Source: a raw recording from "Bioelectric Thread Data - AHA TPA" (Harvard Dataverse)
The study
The authors make fibrin threads seeded with human iPSC-derived cardiomyocytes (WTC-GCaMP6f line), meant to carry excitation between pieces of heart tissue, and stitch them into an isolated, perfused healthy rat heart.

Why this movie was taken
It is one of repeated trials, paced and unpaced, on one heart that received three sutures in turn, made to test suture delivery. It shows the left ventricle with suture 3. Left: raw fluorescence, grey. Right: dF/F, black-purple-orange-pale yellow, square-root scale, against a running 4 s resting baseline, lightly smoothed and damped in dim areas. The channel (inferred green camera) mixes GCaMP6f calcium, human cells only, with a weak di-4-ANEPPS voltage signal from the rat heart (1-2%, brightening on depolarisation). Each panel is about 10 mm wide (last logged field). The trigger channel logs 24 pulses, first at 0.57 s, then every 0.666 s; a pulse does not imply a response. Electrode site is not recorded (probably the suture), nor is use of a contraction blocker. 546 frames, each averaging 30 ms, cover 16.38 s. Motion is uncorrected, so flicker at edges can be movement, and glow beside tissue scattered light.

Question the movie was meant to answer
During 1.5 Hz pacing, does fluorescence change in the field, where, and with what timing relative to the pulses?

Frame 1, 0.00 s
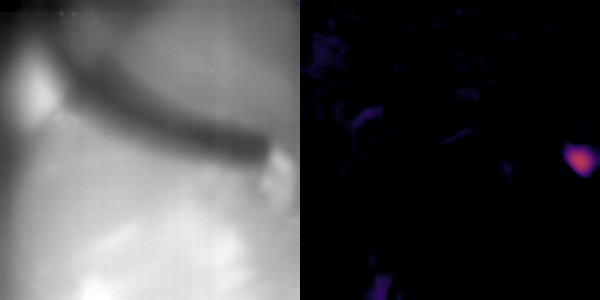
Two populations of cardiac muscle are in view: the perfused rat left ventricle and the human iPSC-derived cardiomyocytes carried by the fibrin suture. In both, depolarisation opens L-type calcium channels, and calcium release from the sarcoplasmic reticulum then triggers contraction, although stem-cell-derived myocytes are usually immature, with slower calcium cycling and often their own automaticity. Only the human cells carry GCaMP6f, so a large transient points to them, while rat depolarisation should add just 1-2% through di-4-ANEPPS. Pacing at 1.5 Hz will test whether tissue here follows each pulse. It cannot by itself show that human and rat cells are coupled, since a stimulus at the suture could capture the human cells directly.

The ventricle is quiet at this sensitivity, but one compact patch is already raised, 0.57 s before the first logged pulse. It sits on the bright material at one end of the dark curved band, possibly where the suture emerges. The unpaced view of this suture lacks the band, so the band could be the pacing electrode or its lead rather than the thread. The patch's rise, roughly 6% on this scale, is too large for the voltage dye alone, so human cells are probably partway through a calcium transient. Whether it is spontaneous or follows pacing that began before logging cannot be told yet. The similar bright tissue at the other end shows almost no rise. Motion of this bright edge remains an alternative, and one frame cannot say whether calcium is rising or falling.

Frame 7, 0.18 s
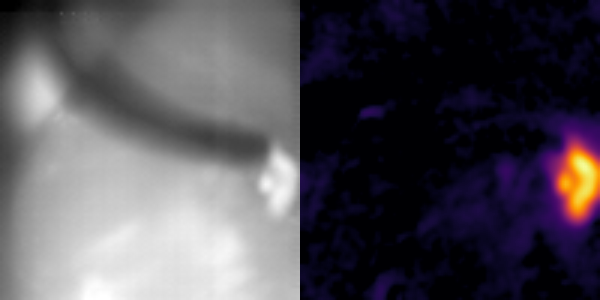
The human cardiomyocytes at this end of the band are on the upstroke of a large calcium transient. Their GCaMP6f signal climbs throughout, fast at first and then slowing, to roughly 20%, and the raw tissue brightens in place, which argues against motion as the main cause. The upper part leads, the lower arm joins within about 30-60 ms and the inner nub by about 0.09-0.12 s, so excitation may be passing between cells, though different activation delays would look similar.

The ventricle, most strongly below the band, brightens weakly and almost together at 0.09-0.12 s, then largely fades while the human signal keeps rising. That independence argues against scattered light and fits a brief rat action potential reported by di-4-ANEPPS, with contraction an alternative. Following the human cells does not prove they drove it.

If pacing was already running, an unlogged pulse would have fallen near -0.10 s, and the present upstroke would be a paced one.

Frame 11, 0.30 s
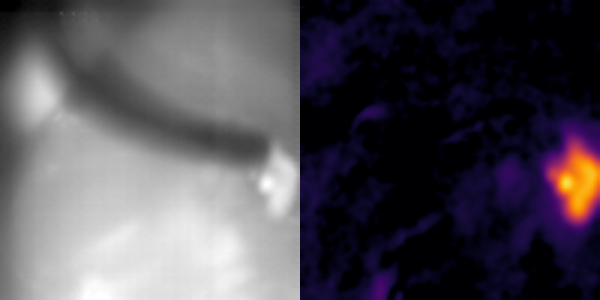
The human cardiomyocytes pass from calcium release into calcium removal, and the cells that fired first recover first. GCaMP6f in the upper part peaks at about 0.18-0.21 s, at just over 20%, then slips to roughly 15%, with the lower arm also falling. The late-starting inner nub keeps rising until about 0.24-0.27 s and is now the brightest spot, and a small spur beside it is still brightening. The order of activation is thus kept in the order of recovery, as expected if local delays set the timing. Reuptake by SERCA and extrusion by sodium-calcium exchange probably drive the fall, though GCaMP6f itself lags free calcium.

The far end of the band shows no comparable transient. The ventricle's diffuse glow dims a little further, compatible with rat repolarisation. The faint crescents lingering along the band's edges and the ventricular surface look more like displacement, probably contraction, than calcium.

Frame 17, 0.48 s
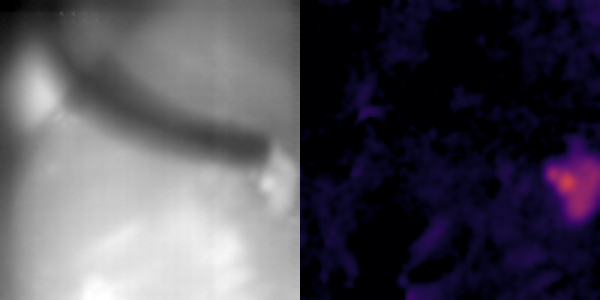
The human cardiomyocytes keep clearing calcium while the rat ventricle appears to fire again on its own. GCaMP6f falls smoothly from about 15% to 2-4% across most of the patch. The late-starting nub still trails, dropping from about 20% to 7%, so the staggered recovery persists.

At 0.42 s the ventricle beside and below the patch brightens faintly. At 0.45 s the glow reaches much of the ventricle on both sides of the band, and by 0.48 s it is mostly gone. This resembles the first flash 0.33 s earlier. Much of the wall brightens within a frame or two and with no clear origin at the human patch, as expected if a fast ventricular wave crosses the field within one exposure. A brief flash suits the rat, whose ventricular action potential lasts only about 40 ms to 90% repolarisation in other isolated hearts (PMC4848716). Contraction could contribute.

The second flash precedes the first logged pulse and has no matching human transient. The rat therefore need not have been driven by the human cells, and may be beating near 3 Hz. The human cells' failure to respond could mean refractoriness or a lack of coupling.

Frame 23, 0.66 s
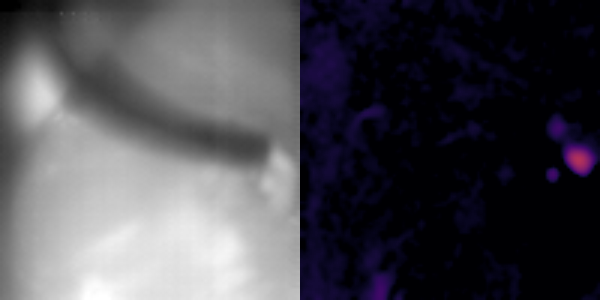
The human cardiomyocytes complete one calcium cycle and begin another just after the first logged pulse. Most of the patch is back at its running baseline by 0.60 s, although raw fluorescence in the upper part is still creeping down when the new upstroke interrupts it, so clearance may not be finished. The late-starting nub and its spur clear last, leaving only a small residue. At 0.63 s, about 60 ms after the 0.57 s pulse, a tiny spot of GCaMP6f signal appears in the upper part, then grows to roughly 6% by 0.66 s, too abruptly for slow drift. The lower arm stays dark and the nub keeps fading, so the same upper cells lead again, either because they lie nearest the stimulus or because they are the most excitable.

The patch also stood near 6% at 0.00 s, one pacing interval ago. This strengthens the case for pacing already running before logging began, though one interval cannot exclude a spontaneous rhythm of similar period. The ventricle shows no third flash yet; a 0.33 s rhythm would predict one near 0.78 s. The faint spot at the band's tip, visible before this upstroke, could be motion.

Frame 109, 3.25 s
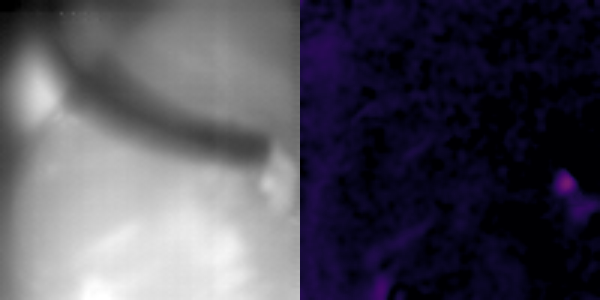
The human cardiomyocytes repeat the same calcium cycle at a fixed phase to each pulse, and on one beat an extra islet of cells joins in. The upper part reaches half-rise about 0.12 s after every pulse, the lower arm about 0.06 s later and the nub about 0.12 s later. The patch peaks just above 20%, and the nub again clears last. Each fall is cut short by the next upstroke, without visible build-up from beat to beat. The constant latency favours capture over free automaticity.

After the 1.90 s pulse, two small spots at the band's tip, silent on the other beats, fire one clear transient of about 8%. The spot nearer the patch starts with the upper part and peaks at about 2.13 s, and its farther partner at about 2.22 s; both fade by about 2.6 s. Human cells therefore probably also sit here, weakly connected or near threshold, so that excitation reaches them only occasionally. A chance spontaneous beat is less likely, since it starts with the paced response. The spur likewise reached about 7% on the first beat but only about 3% since.

The rat ventricle flashes every 0.33 s without a gap, about 0.21 and 0.54 s after each pulse. The phase looks fixed, but a rat rhythm near 3 Hz would give two beats per pulse by coincidence, so this is not evidence of coupling.

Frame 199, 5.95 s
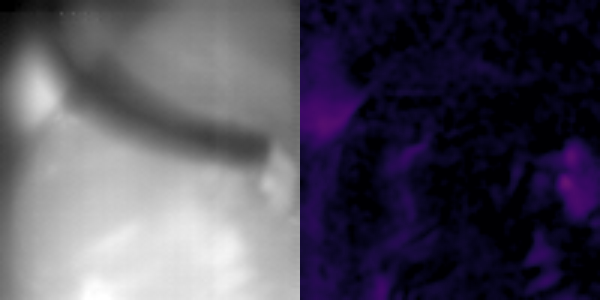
The human cardiomyocytes hold a steady paced calcium cycle, answering every pulse of this interval with the same delay and sequence. The upper part reaches half-rise close to 0.12 s after each pulse, the lower arm 0.06 s later and the nub about 0.125 s later. At 5.38 s, for example, the upper part is high and the lower arm rising while the nub is dark; the nub catches up by 5.62 s and again clears late. If excitation spreads directly across these roughly 1 mm gaps, it travels at only about 2 cm/s to the lower arm and under 1 cm/s to the nub. Such slowness fits sparse or poorly coupled immature myocytes, though a winding path or slower calcium release would look alike.

Transient height and the level reached before each new beat barely change in the raw tissue. A little more signal above the running baseline is left at 5.95 s than at 5.29 s, but the raw level is no higher, so calcium removal has not slowed. The upper spot then begins its next upstroke.

The tip islet stays silent. The rat ventricle keeps flashing every 0.33 s, including mid-decay at 5.77 s, about 0.54 s after the pulse, so two rat beats still fall in each human cycle. Shared timing alone does not separate coupling from a similar independent rate.

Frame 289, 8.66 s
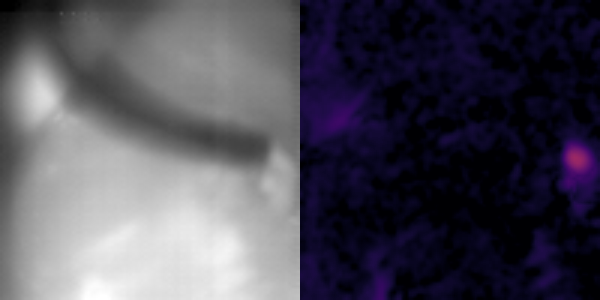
The human cardiomyocytes miss a beat. They answer the 5.90 s pulse at the usual 0.12 s to half-rise, then the 6.56 s pulse 30 ms late, and do not answer the 7.23 s pulse at all. Lengthening delay followed by failure is what cells near the limit of recovery would show, as in Wenckebach-like block; a weaker stimulus would look similar. The heart surface shifts by some 10 um from about 6.4 s, so altered electrode contact is possible.

During the pause GCaMP6f keeps falling until the next beat, well below the level reached between paced beats. At 1.5 Hz about a sixth of each transient therefore remains uncleared when the next pulse arrives. The cells resume after the 7.90 s pulse, now faster: half-rise comes at about 0.105 s, and the nub follows the upper part by about 0.095 s instead of 0.125 s. Rest has probably let sodium channels and calcium release recover more fully. The transient starts from a lower level but reaches no higher peak in the raw tissue, so a larger calcium load is not shown; the apparent 25% reflects the lowered baseline.

The rat ventricle flashes straight through the pause at 7.44 and 7.77 s, at its unchanged 0.33 s interval, and again at 8.10 and 8.43 s. Human transients therefore do not drive it. Surface displacement builds before each flash and recedes after it, as expected if the wall relaxes between beats and contracts after depolarisation.

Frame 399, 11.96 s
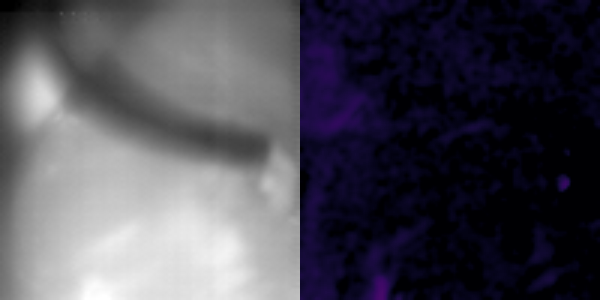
The human cardiomyocytes settle back into a stable, pulse-locked calcium cycle after their pause. They answer every pulse. Half-rise in the upper part is slightly late, about 0.13 s, on the 8.56 and 9.23 s pulses, then returns to about 0.12 s by 10.5 s. The level left between beats climbs back over the first two or three cycles and then holds, so removal again balances release with some calcium still uncleared. The familiar sequence runs: the upper part leads with the lower arm following at 11.39 s while the nub is dark, and the nub joins from 11.48 s and clears last. Peaks settle near 23%, no higher than before the pause. Latency and order show no fatigue or dropout here.

The rat ventricle also keeps its own steady beat, glowing at 11.48 s and more strongly at 11.78 s, about 0.20 and 0.52 s after the pulse. Its interval averages slightly under half the pacing interval, and its flashes are beginning to creep earlier against the pulses. Near 3 Hz is also roughly this heart's rate when unpaced in a separate recording (2.9 Hz), so the 2:1 relation is probably coincidental rather than driven. Displacement that builds before each glow and recedes after it fits relaxation ending and contraction following, so the glow itself is better read as depolarisation, with some motion mixed in.

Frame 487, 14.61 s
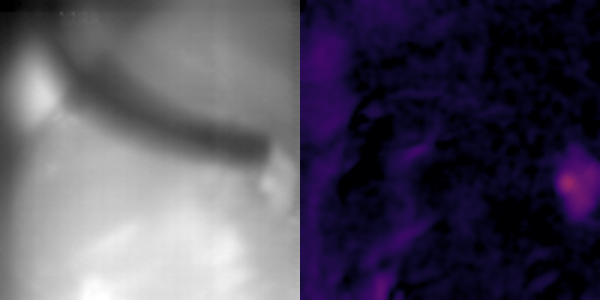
The human cardiomyocytes are still captured once per pulse, with delay, order and clearance unchanged. After the pulse due at 13.89 s, GCaMP6f rises first in the upper part by 14.04 s, fills the lower arm by 14.13 s and reaches the nub by 14.19 s. Half-rise in the upper part stays within 2 ms of 0.12 s on each answered pulse here, and the tip islet remains silent. The patch seems to hold more signal late in the beat, with about 2-3% still above the running baseline at 13.95 s and up to 4% at 14.61 s. The raw tissue, however, falls to the same level as in earlier cycles, so the calcium pumps have not visibly slowed, and nothing points to alternans or accumulation.

The rat ventricle beats through, glowing at 14.10 s while human calcium is rising and at 14.43 s while it falls. Its flashes now come about 0.18 and 0.51 s after the pulse, some 30 ms earlier than at the start, whereas the human delay has not moved. The rat therefore runs slightly faster than two beats per pulse, as an independent rhythm would, and is held neither by the stimulus nor by the human cells. Displacement appears before each glow and subsides after it, as relaxation followed by renewed contraction should. A slower shift of the heart surface begins near 14.4 s.

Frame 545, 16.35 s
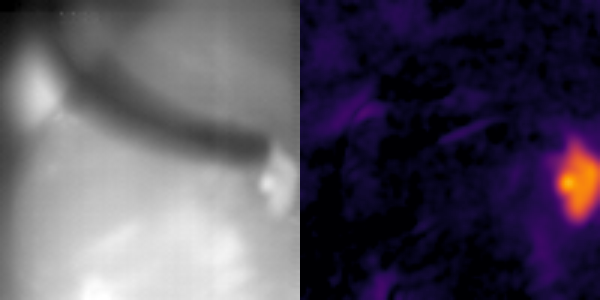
The human cardiomyocytes skip a second beat and then resume on the final pulse. They answer the 14.56 s pulse only slightly late, by about 6 ms, yet do not respond to the pulse due at 15.22 s. GCaMP6f keeps falling, and by 15.69 s even the slow-clearing nub shows none and the raw tissue is dim, below the level reached between paced beats. As at the first miss, the heart surface has just shifted by about 10 um, so altered electrode contact, incomplete recovery of excitability, or both could explain the failure.

The final pulse, at 15.89 s, captures them again. The upper part reaches half-rise about 0.11 s later, and the lower arm and nub follow sooner than usual, the nub about 0.09 s behind instead of 0.125 s. The peak is near 25% on this scale by 16.17 s, but in the raw tissue it is no higher than before the pause; the transient is larger only because it starts from a lower level. Rest thus probably speeds excitation and conduction rather than raising peak calcium. Return in phase favours pacing over free automaticity. At 16.35 s most of the patch still holds 10-15%.

The rat ventricle flashes through the pause, including at 15.75 s, and again at 16.08 s, with its 0.33 s interval unbroken. Rat activity therefore does not require each human beat. Its flashes are now about 40 ms earlier against the pulses than at the start, further evidence that it keeps its own time.

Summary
Human iPSC-derived cardiomyocytes carried by the suture, at one end of the dark band, produce large GCaMP6f transients of roughly 20-25%. The upper cells begin to rise about 0.06-0.07 s after a pulse and reach half-rise at 0.12 s, the lower arm follows 0.06 s later and the inner nub about 0.12 s later, clearing last. If this is conduction across about 1 mm, it is slow, near 1-2 cm/s. A transient at 0.00 s fits an unlogged pulse at about -0.10 s.

The human cells answer 22 of the 24 logged pulses. They miss those at 7.23 and 15.22 s and resume on the next pulse each time, with a shorter delay and quicker spread to the nub. The response before the first miss is 30 ms late, and before the second only 6 ms. Two spots at the band's tip fire once, after the 1.90 s pulse.

In raw fluorescence the transients do not grow and clearance does not slow; apparent changes near 6, 8 and 14 s come from the 4 s running baseline falling around the pauses.

The rat ventricle flashes by about 1% every 0.332 s, 49 times without a gap, including through both pauses. Its phase against the pulses creeps about 40 ms earlier while the human delay stays fixed. It is beating on its own near 3 Hz.

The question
Answered for the human cells. Fluorescence clearly changes during 1.5 Hz pacing, chiefly at one suture end, locked to the pulses. The upstroke at 0.63-0.66 s, the decay at 0.48 s, the near-empty patch at 11.96 s and the last transient at 16.35 s show the cycle. Comparison recordings agree: the same patch follows 16 of 16 pulses at 1 Hz, 22 of 24 in the other 1.5 Hz run and 21 of 33 at 2 Hz, while an unpaced view of this suture shows no human transients, though it is framed differently.

The weak ventricular signal is not a response to pacing. It appears about 0.2 and 0.55 s after pulses only because the rat's rate is close to twice 1.5 Hz. It runs at 2.9 Hz unpaced and about 3.0 Hz during 1, 1.5 and 2 Hz pacing, and in the other 1.5 Hz run it sits about 0.09 s later against the pulses. It appears almost together across the wall and wall motion follows it, which favours depolarisation, with some motion mixed in. There is no sign of human-to-rat or rat-to-human conduction here, and the far end of the band moves with the rat beat but shows no human transient.

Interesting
1. The human cells seem to be near their following limit at 1.5 Hz. All pulses capture at 1 Hz, an occasional one fails at 1.5 Hz, and about a third fail at 2 Hz. In the other 1.5 Hz run the delay also lengthens over several beats, though it partly recovers before the block. This fits incomplete recovery of excitability, with marginal stimulus strength an alternative. Both misses here also follow a slow shift of the heart surface of about 10 um, recurring every 8 s, which could change electrode contact; but similar shifts cause no misses at 1 Hz. Fairly confident of the rate dependence, low confidence about the shift; vary current and rate, and record a contact-independent stimulus.

2. The pauses expose a calcium level below that reached between paced beats: about a sixth of each transient remains when the next pulse arrives. Reuptake is therefore incomplete at 1.5 Hz, although GCaMP6f's own decay contributes. Moderately sure; compare pacing rates with a fixed baseline, or enhance SERCA activity.

3. Rat and human muscle lie together yet keep separate rhythms. In another study, human patches placed on rat epicardium were also uncoupled, whereas grafts injected into the wall were coupled after four weeks (PMC4498815). A freshly placed suture has had little time to form gap junctions, so independence is not surprising. High confidence that the rhythms are separate in this recording; record an ECG and ratiometric voltage with a contraction blocker, and repeat after days of healing.

